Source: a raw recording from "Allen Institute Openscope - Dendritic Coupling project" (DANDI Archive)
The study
The project images pyramidal neurons of layer 2/3 or layer 5 in the visual cortex of awake mice, at the distal apical dendrites and at the cell bodies below, and asks whether coupling between the two depends on how well visual input matches predictions.

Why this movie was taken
It is one of many recordings, here with movies only in their habitual forward direction. Head-fixed male mouse 635489 (Cux2-CreERT2;Camk2a-tTA;Ai93, 146 days old), lateromedial visual area; GCaMP6f in layer 2/3 pyramidal neurons brightens when calcium rises with activity. Two-photon planes recorded simultaneously: left, nominal 46 µm, aimed at apical dendrites (may include upper somata); right, nominal 185 µm, aimed at cell bodies. A bright cell can ghost at the same spot in the other panel (crosstalk). Movies: 'worms' 0.8-9.8 s, 'flower' 10.8-19.8 s, 'Touch of Evil' 20.8-29.8 s, 'worms' 30.8-39.8 s, 'flower' 40.8-49.8 s, with 1 s blank screen between. Recorded running speed is 0 cm/s throughout. The 50.17 s clip has 160 frames, about 0.32 s apart, each averaging 3 raw frames (9.5 Hz); motion-corrected and denoised by the authors. Contrast is fixed but separate for each panel, gamma 0.7; panels are shrunk. Scale not recorded; orientation may be rotated or mirrored. The excerpt was not chosen for its content and may be uneventful.

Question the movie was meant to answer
Does fluorescence change at either depth during the clip, where and when, and does any change relate to the movies or to the other plane?

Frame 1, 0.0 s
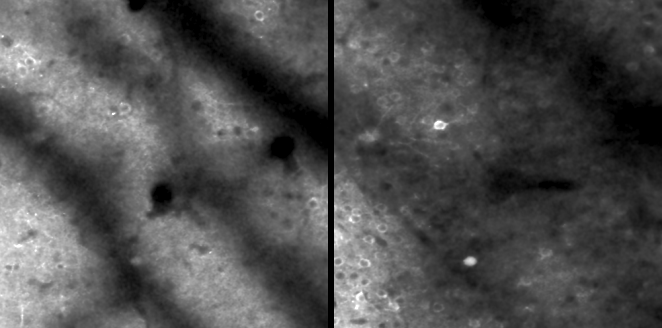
Layer 2/3 pyramidal neurons of the lateromedial visual area gather two kinds of input: synapses near the soma, largely feedforward, and synapses on apical tufts near the pia, where much feedback from higher areas arrives, as known from other work. Spikes and dendritic events let calcium in; GCaMP6f binds it and brightens within tens to hundreds of milliseconds, fading more slowly. By sampling both depths during familiar movies, the experiment can test whether tuft and soma activity rise together.

At the shallow plane, the fine bright haze is neuropil, densely packed dendrites and axons too thin to separate, with a few ring-shaped somata showing that upper layer 2/3 is included. Surface vessels shade the broad dark bands, and the round black holes are probably vessels diving into cortex. Deeper, many somata appear as rings because the indicator is excluded from the nucleus. One ring is far brighter and its proximal dendrites are visible, so it may be active or express more indicator. Another soma is filled throughout, suggesting indicator has entered its nucleus, often a sign of heavy expression or poor health.

The animal is stationary and the first movie has not begun, so this is a baseline; one frame cannot separate resting brightness from activity.

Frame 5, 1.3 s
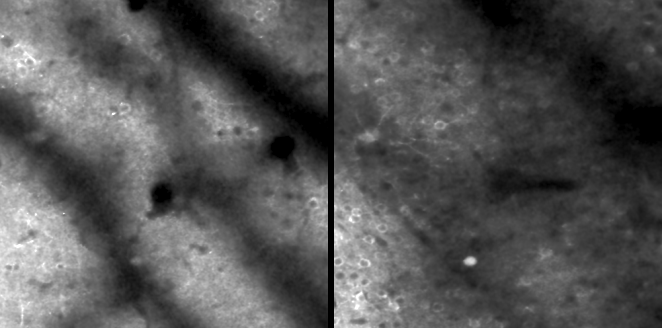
Individual layer 2/3 cell bodies are firing sparsely, in brief separate events. The very bright deep soma has fallen to a modest ring by 0.3 s and stays there, so most of its initial brightness was a calcium transient, probably the tail of a short spike burst, rather than high indicator expression. Calcium extrusion and buffering, followed by GCaMP6f unbinding, would produce this rapid fall.

Two other deep somata, one above the dendrite-rich region and one in the brighter cell patch, rise together at about 0.6 s, peak near 0.9 s and have largely faded by 1.3 s. Their rise straddles the onset of 'worms' at 0.8 s; with averaged frames and a single onset, a visual response cannot be told from coincident spontaneous firing. The filled soma shows no transient here.

Broad neuropil is not flat: it brightens by roughly 3-5% at both depths between 0.3 and 1.3 s, still rising after the two somata peak. This could be many small axonal and dendritic signals driven by shared input, though a shared optical change could add. It identifies no single cell's tuft, so tuft–soma coupling is not shown.

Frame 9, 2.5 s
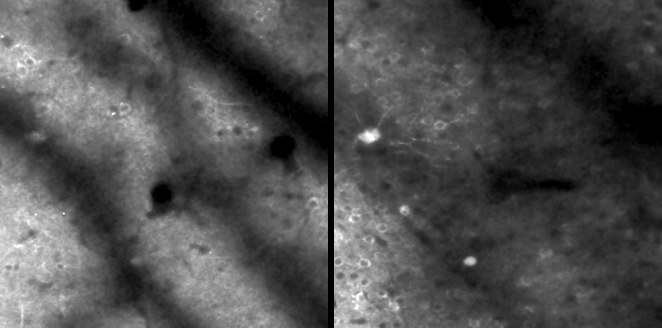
One deep pyramidal neuron fires strongly about a second into 'worms', and calcium rises through its soma and dendrites together. The large soma beside the branching processes is already slightly bright at 1.3 s, climbs steeply through 1.6 and 1.9 s and holds a plateau to a maximum near 2.5 s; such a climb suggests a burst of spikes. Processes radiating around it rise with it, so most are probably its basal and proximal dendrites, filled by back-propagating spikes, though local synaptic input could add. The dendrites peak sooner, at 1.9 s, and have lost most of their signal by 2.5 s while the soma is still at its brightest: thin branches, with more membrane per volume, probably clear calcium faster.

A smaller soma nearer the brighter cell patch lights up abruptly at 2.2 s and is still bright at 2.5 s. The delay does not show that one cell drives the other.

The faint spot at the large soma's matching shallow position brightens at 1.9 s, as crosstalk would. Broad neuropil at both depths is meanwhile slipping back from its 1.3-1.6 s rise, so the burst has no matching tuft-wide increase, and one movie presentation cannot establish visual drive.

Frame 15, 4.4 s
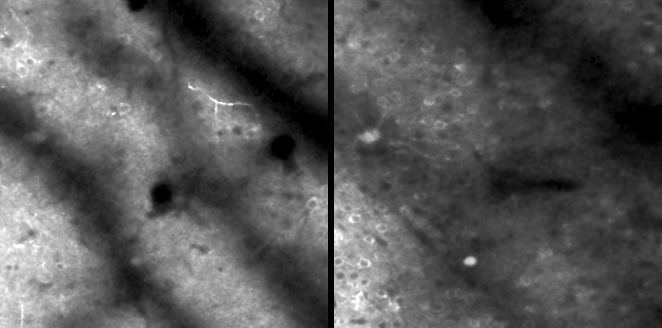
A shallow dendrite has just had a large calcium event: at 4.4 s, about 3.6 s into 'worms', its faint branch brightens within one frame along nearly all its visible length, including a side branch barely visible before. Such rapid, extended entry probably reflects voltage-gated calcium channels opened by back-propagating spikes or a regenerative dendritic spike, rather than one synapse's input. A short shallow structure some distance away lights in the same frame. Broad neuropil also brightens at both depths, by about 3% since 4.1 s, so the branch may have been recruited during a shared rise in input, although it brightens far more than the haze around it.

The deep plane shows no matching branch, so crosstalk does not explain this. Two small deep somata in and above the dendrite-rich region brighten at 4.1-4.4 s, but nothing connects them to the branch; the parent cell is unidentified.

The filled soma is not inert: it flashes at 3.5 s and is nearly back by 4.1 s, so its firing can still raise visible calcium. The large deep soma is meanwhile dimming gradually, consistent with clearance of a heavy calcium load, which makes it an unlikely source for the dendrite's sudden rise.

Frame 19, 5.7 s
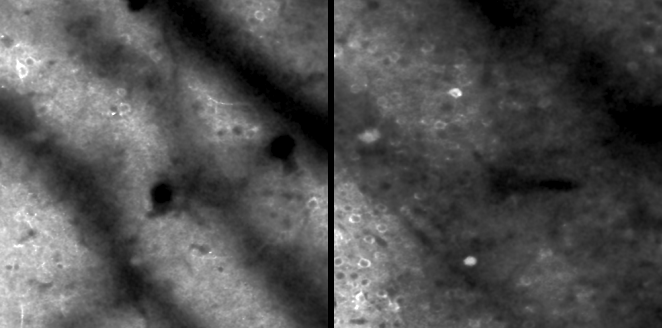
The dendrite's calcium event is ending as another deep neuron fires. The shallow branch is brightest at 4.7 s, then dims along its whole visible length to a faint line by 5.7 s. This shared decline fits one brief branch-wide calcium load being cleared, with indicator unbinding also limiting the fall; it does not tell a back-propagated from a local dendritic spike.

In the dendrite-rich deep region, a soma brightens slightly at 5.0 s, jumps at 5.4 s and is already falling at 5.7 s, suggesting a short spike burst. It rises as the branch is fading, so it is unlikely to have driven that event. A faint ring at its matching shallow position is probably crosstalk.

Two upper somata also brighten: one beside the dark vessel hole, modestly, at 5.0-5.4 s, another in the bright cell cluster at 5.4 s. Broad neuropil at both depths falls from its 4.4 s peak, lifts slightly as these cells fire at 5.4 s, and drops again by 5.7 s. A weak shared input could tie these events together, but no soma is matched to its own dendrite and no link to 'worms' is shown. The large deep soma and its dendrites keep fading.

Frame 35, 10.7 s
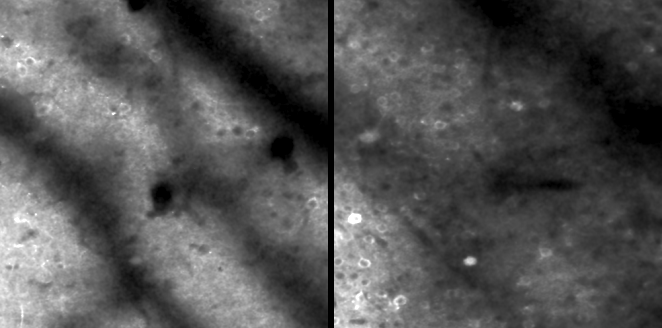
Activity keeps passing between single layer 2/3 neurons in brief, separate bursts. The deep soma that jumped at 5.4 s is a dim ring again by 6.6 s. One upper soma, across the large surface vessel, then fires hard: it is an ordinary ring at 6.6 s, brilliant at 7.3 s and nearly back to a ring by 8.2 s. No comparably bright deep cell matches it, so it is not a ghost of one. A deep soma beyond the dendrite-rich area fires at 7.9 s, and one low in the bright patch becomes one of the brightest cells at 8.5 s; both fade within about a second.

Around the blank, a deep soma in the bright patch surges in the 10.7 s frame. Another lower in the patch and the cell beyond the dendrite-rich area have already begun to rise at 10.4 s, in the blank, so 'flower' at 10.8 s cannot have started those two. The brightest cell's averaged frame spans the onset, leaving spontaneous firing, an offset response and onset drive all possible.

Broad neuropil dips near 10.1 s and rises about 3-5% at both depths by 10.7 s, alongside these cells. The shallow spot matching the brightest soma is probably crosstalk, so coupling remains unshown.

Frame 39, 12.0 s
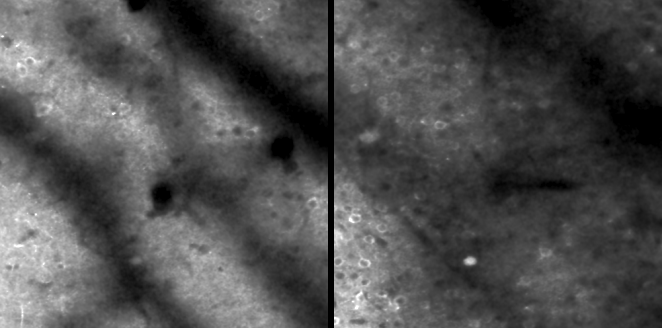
The neurons that fired around the blank are returning to rest, and 'flower' recruits no obvious strong new burst inside the field in its first second or so. The brightest deep soma, almost filled at 10.7 s, is already dimmer at 11.0 s and a modest ring by 12.0 s. This fast-then-slower fall fits a spike burst that has stopped, with calcium being pumped out and buffered while GCaMP6f unbinds. The lower soma in the same patch and the one beyond the dendrite-rich area also fade, mostly by 11.4 s.

The last two had begun rising before the onset, so 'flower' did not start their firing. The brightest cell is different: its whole rise fell in the averaged frame spanning 10.8 s, and a very brief response could peak and decline this quickly. A single trial cannot separate that from spontaneous firing or an offset response to 'worms'.

The shallow spot matching the brightest soma dims with it, supporting crosstalk. Broad neuropil at both depths holds its raised level to about 11.4 s, then falls by roughly 3%. Because that rise began in the blank, it is not a clear signal of the 'flower' onset.

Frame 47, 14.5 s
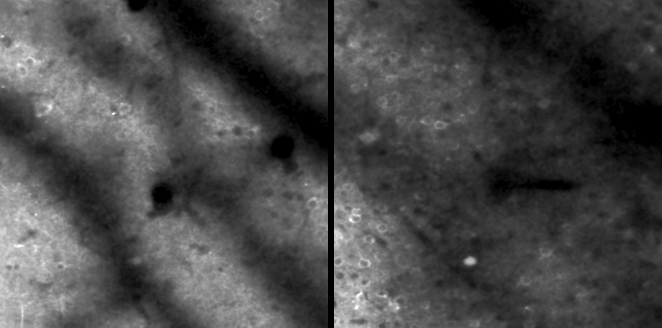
Layer 2/3 activity appears at both depths about two seconds into 'flower', giving the closest pairing of dendrite and deep soma so far. At 12.9 s a short shallow dendrite segment lights up, and in the same frame a deep soma lying almost beneath it fires. The segment is elongated, unlike a ghost of the soma. It stays bright at 13.3 s and fades at 13.6 s, just as the soma surges again to about twice its first size. The first event could be one cell's soma and tuft firing together, but the larger second burst leaves the segment dark, so either the tuft was not invaded that time or the segment belongs to another cell.

An upper soma at the edge of the large surface vessel complicates this: it too rises at 12.9 s, nearly fills at 13.3 s and falls by 14.2 s, without a matching deep cell, and the segment could be its own. A second short segment nearby also peaks at 12.9 s.

A soma in the bright patch fires at 14.2 s, the one that fired near the 'worms' onset. Broad neuropil is raised at both depths until 13.3 s, then falls by about 5-7% by 14.5 s, so these events start during a shared active phase rather than against a level background.

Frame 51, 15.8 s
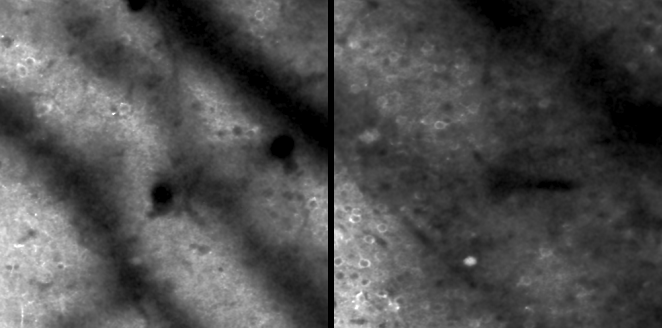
The imaged layer 2/3 population passes through its quietest phase so far about four to five seconds into 'flower'. Broad neuropil at both depths reaches its lowest level at 14.5-14.8 s, some 4-5% below its average, and recovers much of that by 15.8 s. The dip at both depths suggests reduced shared input to the local network, although a small shared optical change could contribute.

In the deep bright patch, the soma that fired at 14.2 s has lost most of its extra brightness by 14.8 s and dims only slightly afterwards, as expected when firing has stopped and calcium is being cleared. The paired soma beside it and the other rings there change little, and the filled soma shows no transient.

At the shallow plane, no branch lights up along its length. A tiny spot beside one upper soma brightens slightly around 15.1-15.5 s, too small and brief to call a dendritic event.

So this part of 'flower' evokes no clear single-cell response at either depth, and coupling cannot be judged. In recordings from mice of this genotype, most one-spike events and many two-spike events were missed under typical population imaging [PMC8060029], so quiet fluorescence does not mean silence.

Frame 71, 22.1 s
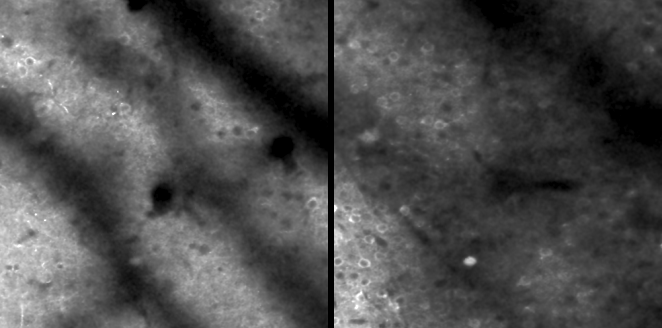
A shallow layer 2/3 dendrite, or a pair of neighbouring branches, has taken in calcium about a second into 'Touch of Evil'. Short segments near the upper somata are faint at 21.1 s and stand out by 22.1 s, while broad neuropil at both depths is slightly below average, so the rise belongs to the branch. Back-propagating spikes or a local dendritic spike could do this. They are not the vertical segment that lit at 12.9 s, though they lie close to it.

A deep soma at the edge of the bright patch is still at rest at 20.5 s, rises at 20.8-21.1 s, fires again at 21.8 s and fades by 22.1 s. It is the cell that fired 1.4 s into 'worms'. Its start follows the 20.8 s onset closely, so onset drive is possible, but one trial cannot show it. It lies well away from the segments, so nothing links the two or suggests crosstalk.

Late 'flower' stays sparse: one soma low in the deep patch brightens at 18.6-18.9 s and dims by 19.9 s. In the blank, the low-patch cell that burst at 8.5 s fires again at 20.2 s. Brief flashes at the shallow field's edges are too cut off to identify. Single-cell activity continues, without a clear population response.

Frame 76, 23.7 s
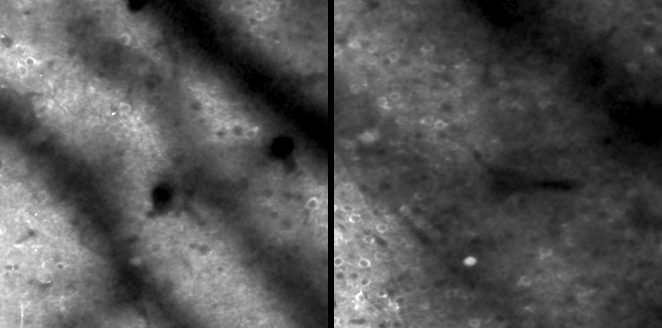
The shallow dendritic calcium event is ending about two to three seconds into 'Touch of Evil'. The short segments near the upper somata are brightest at 22.4-22.7 s, remain clear at 23.0 s, then fade together to about half by 23.7 s. Their shared time course makes one dendrite, or sister branches of one cell, more likely than unrelated neighbours, though no connection is visible. The slow fade would fit a sizeable calcium load, or some continued entry early on, followed by clearance and GCaMP6f unbinding.

At the deep plane, one of the paired somata in the dendrite-rich region brightens modestly at 23.3-23.7 s, probably after a few spikes. It lies roughly beneath the segments but rises as they dim, so it is unlikely to have driven their main event, and crosstalk does not fit either.

Broad neuropil moves the opposite way to the branch: it is low at both depths while the segments are brightest, then rises by about 4-5% between 23.0 and 23.7 s. The dendritic event was therefore local, whereas the later rise looks like input or activity shared across the tissue, some three seconds into the film and with no repeat to test it against.

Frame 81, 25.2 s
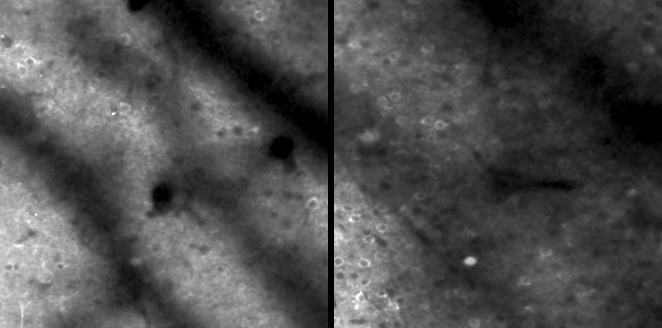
Layer 2/3 activity subsides three to four and a half seconds into 'Touch of Evil', after one last small dendritic rise. At 24.0 s part of the shallow segment group brightens again, weakly, just after the deep soma roughly beneath it peaked at 23.7 s; it then sinks toward the haze by 25.2 s. This order would allow a few somatic spikes to have invaded that branch, but the soma was quiet during the branch's larger event, and both changes fall within a shared rise, so it is only a candidate pairing.

That deep soma does not build into a strong burst but slips back toward a plain ring by 25.2 s, consistent with only a few spikes. Its neighbour in the pair stands out slightly more from 24.3 s, as does an upper soma across the large surface vessel at about 24.9 s. Both changes are small; a few spikes could cause them, but neither is a clear transient.

Broad neuropil at both depths stays raised until 24.3 s and then falls by about 4% to 25.2 s. This common decline suggests that shared local input has eased, and nothing in this single showing ties it to the film.

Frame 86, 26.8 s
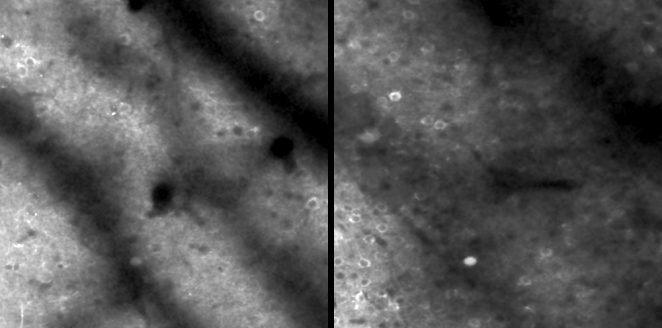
A deep layer 2/3 neuron starts a strong calcium transient about six seconds into 'Touch of Evil', after more than a second of near quiet. Its soma, one of the pair in the dendrite-rich region, stays a faint ring through 26.5 s and is brilliant by 26.8 s. A jump this large within one averaged frame suggests several spikes in quick succession, opening voltage-gated calcium channels. Its cytoplasm brightens while the nucleus stays dark, as expected for nucleus-excluded indicator. The adjoining soma barely changes, so strong firing is not shared even with its closest neighbour.

No process stands out around this soma, and no shallow branch lights up at 26.8 s, so its apical dendrites either carry too little calcium to see or lie outside the shallow plane. The upper soma across the large surface vessel is slightly brighter, a weak change that may be a few spikes.

Broad neuropil does rise, by about 4-5% at both depths from 25.6 to 26.8 s. The burst therefore comes near the top of a shared swell, perhaps common input that pushed this one cell past threshold; that is a guess, and one such event cannot be tied to the film.

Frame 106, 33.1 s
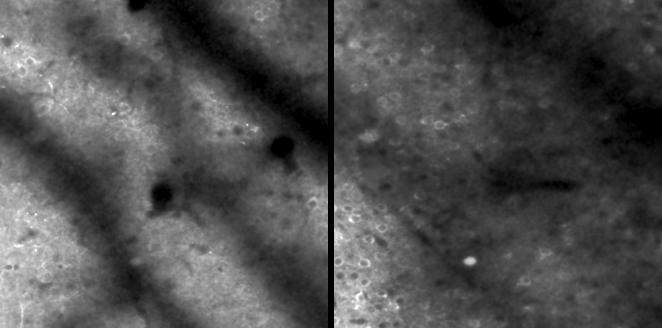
Single layer 2/3 neurons keep firing in turn, and the dendrite that was active in 'Touch of Evil' takes in calcium again in the second 'worms'. By 32.2 s the same three short shallow segments stand out in the same places as at 22-23 s, and they persist at 33.1 s. This is about a second and a half after onset in two different films, but no such event followed the earlier onsets of 'worms' or 'flower', so it is not a reliable response. Broad neuropil is near average or falling, so the event is local.

The deep soma that surged at 26.8 s has mostly dimmed by 27.8 s, then brightens again, less strongly, at 28.7-29.0 s, probably a second, smaller burst. It lies roughly under the branch but is quiet when the branch lights, so neither crosstalk nor its bursts readily explain it. The upper soma across the large surface vessel is brilliant at 27.8-28.4 s, then decays; no comparably bright deep cell matches it.

A deep soma low in the bright patch rises in the 30.6 s frame and peaks at 30.9 s, straddling the onset of 'worms'. Neuropil also swells at both depths, by about 3-4% from 30.0 to 30.6 s, starting in the blank rather than with the film.

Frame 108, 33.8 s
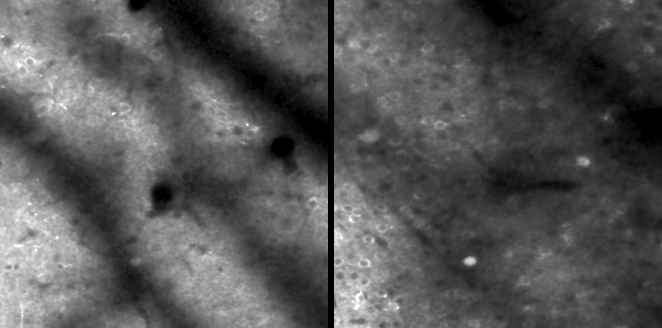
Layer 2/3 neurons at both depths become active together about two and a half to three seconds into the second 'worms'. The strongest deep cell, next to the end of the deep dark vessel, is lost in the background at 33.1 s, bright at 33.4 s and still bright at 33.8 s. That sudden, sustained rise suggests a short spike burst, perhaps with continued firing. Its nearly filled profile may mean the plane grazes cytoplasm above or below the nucleus.

Several other scattered deep cells brighten more weakly by 33.8 s, some beside the pial vessel's shadow and others below the active cell. Broad neuropil rises with them, by about 4-5% at both depths since 33.1 s. A coordinated swell of this kind suggests input shared across the local network, with single cells recruited sparsely from it.

The shallow branch remains loaded with calcium, and its lower fork brightens afresh at 33.4-33.8 s, perhaps from renewed entry during the same swell. It lies far from the strongest deep soma, which has no clear shallow ghost, so neither connection nor crosstalk is supported. This deep cell showed no matching event in the first 'worms', so reliable visual drive remains unshown.

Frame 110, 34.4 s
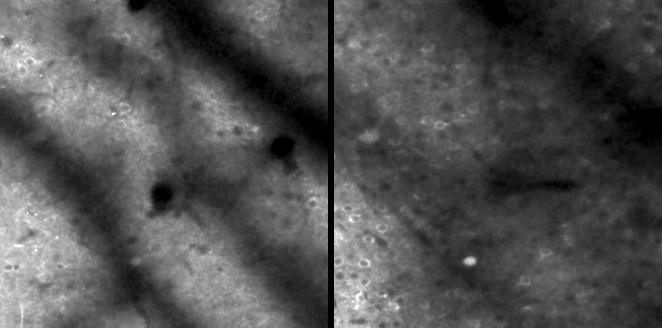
A loosely clustered bout of layer 2/3 activity at both depths ends about three to three and a half seconds into the second 'worms'. The deep soma beside the vessel end is already dimmer at 34.1 s and almost lost in the background by 34.4 s, so its firing probably stopped near 33.8 s; so fast a fall fits GCaMP6f after a short burst. A cell below it peaks slightly later, at 34.1 s, as does one near the pial vessel's shadow, before both fade, so these cells fired close together but not in step.

The shallow branch, including its fork, also sinks toward the haze by 34.4 s, as do small bright segments near one dark vessel hole. Broad neuropil falls in the same interval, by about 3% at both depths, so the decline spans the tissue. The filled soma and several resting rings keep their brightness, making a focus shift an unlikely main cause.

Neuropil, scattered somata and the branch rising and falling within one second strengthen the case for shared input. This is loose co-activity, not tuft–soma coupling: no soma is matched to its own dendrite, and without a repeat in the first 'worms' visual drive is not shown.

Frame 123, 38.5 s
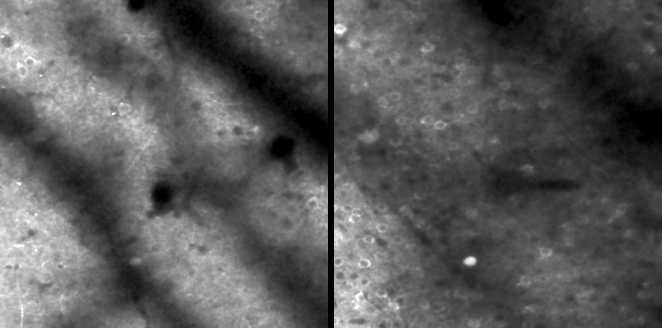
Layer 2/3 is mostly quiet for about two seconds after the loose bout, then activity builds across both depths. The filled soma flashes at 36.9 s and again, larger, at 37.9-38.2 s. A cell with indicator in its nucleus can therefore still produce calcium transients, so it is not simply inert.

At 38.5 s, 7.7 s into the second 'worms', a deep soma at the edge of the field fires: it cannot be picked out at 37.9 s but is brilliant at 38.5 s. So abrupt a rise suggests a spike burst rather than a cell drifting into view. Another deep soma, just above the dark vessel, becomes a visible ring, more weakly, as after a few spikes.

Broad neuropil climbs steeply at the same time, by about 5% in the shallow plane and 7% in the deep one from 37.5 to 38.5 s, the largest shared rise so far. This suggests strong common input or a brief change of brain state, with few cells firing enough to stand out. The mouse is not running.

A small shallow spot beside the large vessel brightens at 38.5 s but matches neither new deep soma's position, and the earlier branch does not recur. Coupling of one cell's tuft and soma remains unshown, and the first 'worms' had no similar event.

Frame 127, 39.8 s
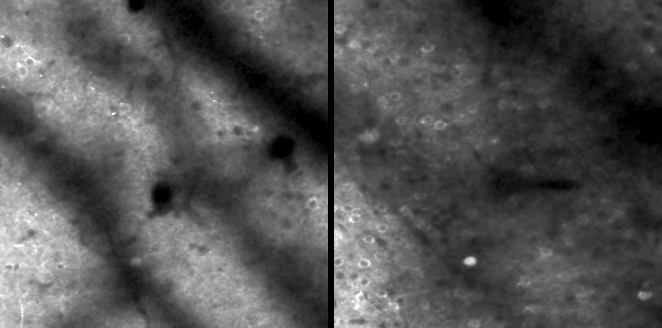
Layer 2/3 neurons fire in a loose relay as a broad wave of activity subsides through the last second of the second 'worms'. Neuropil at both depths is still at its peak at 38.8 s and falls steadily to near average by 39.8 s, while single cells rise and clear on their own schedules. The edge soma is brightest at 38.8 s, fades from 39.1 s and is nearly lost by 39.8 s, while the weak ring above the dark vessel is mostly gone by 39.1 s. A mottled deep soma in the dendrite-rich region and a compact spot across that region rise at 38.8 s, peak at 39.1 s and drop at 39.4 s. The spot may be a grazed soma or an apical dendrite in cross-section. A soma in the opposite corner from the edge cell peaks later, near 39.4 s, and is still bright at 39.8 s.

The cells are widely scattered and most neighbours do not fire visibly, but their clustering within the shared neuropil wave makes common drive more plausible than chance overlap alone. The timing differences argue against one synchronous volley. A faint shallow spot at the edge soma's position is probably crosstalk, and no shallow branch matches these somata, so coupling between a cell's tuft and its soma remains unshown.

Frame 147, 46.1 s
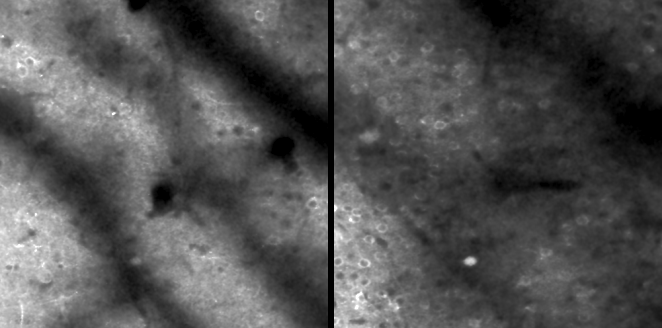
Deep layer 2/3 neurons fire one after another through the start of the second 'flower', while most neighbours stay quiet. A ring at the edge of the bright patch is at rest at 40.4 s, bright at 40.7 s and filled at 41.0 s, one of the stronger transients here. Its first bright frame spans the 40.8 s onset, so spontaneous firing, an offset response and a prompt onset response all remain possible. The deep soma that burst at 26.8 s also fires, less strongly, at 41.0 s.

About two seconds in, a soma just below the end of the dark vessel is a faint ring at 42.0 s, filled and brilliant at 42.9 s and a modest ring by 43.9 s, fitting a brief spike burst followed by calcium clearance and GCaMP6f unbinding. A faint shallow spot at the matching position comes and goes with it, so it is probably crosstalk rather than tuft calcium. An upper-edge soma at 43.2 s, one above the dendrite-rich region at 43.9 s and another at 45.4 s follow.

Broad neuropil stays modestly raised at both depths from 41 to 44 s and falls by about 4% by 45.4 s. The first 'flower' also had firing near two seconds, but in different cells, so reliable visual drive remains unshown.

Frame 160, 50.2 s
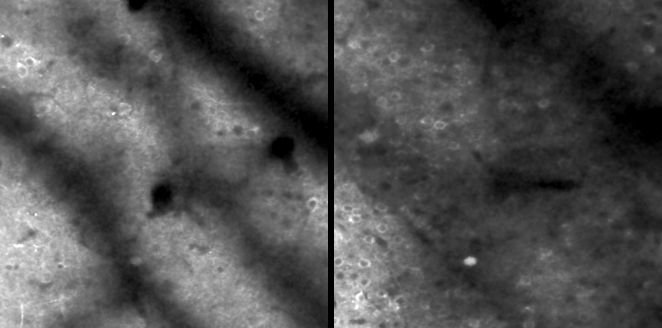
Single layer 2/3 neurons keep firing briefly through late 'flower' and just past its end. The upper soma across the large surface vessel is bright at 47.0-47.3 s and a ring again by 48.0 s, as after a short burst. It is the cell active near 7 and 28 s; bursts during three different films argue against a response specific to one. It fires near the top of a shared swell in which neuropil at both depths rises by about 4-5% from 45.7 to 47.0 s.

At 48.6-48.9 s an upper soma in the bright shallow band and a compact deep soma low in the bright patch rise far apart, with a smaller neuropil rise; the deep one has mostly faded by 49.5 s. A low-patch soma also brightened about 8 s into the first 'flower', but it is a different cell in a different place, and each was quiet when the other fired, so this is not a repeated response. Another upper soma looks slightly clearer by 50.2 s, after the offset, without a deep match.

The clip ends with sparse single-cell bursts on a background that rises and falls together at both depths. Neither visual drive nor coupling of one cell's tuft with its own soma has been demonstrated.

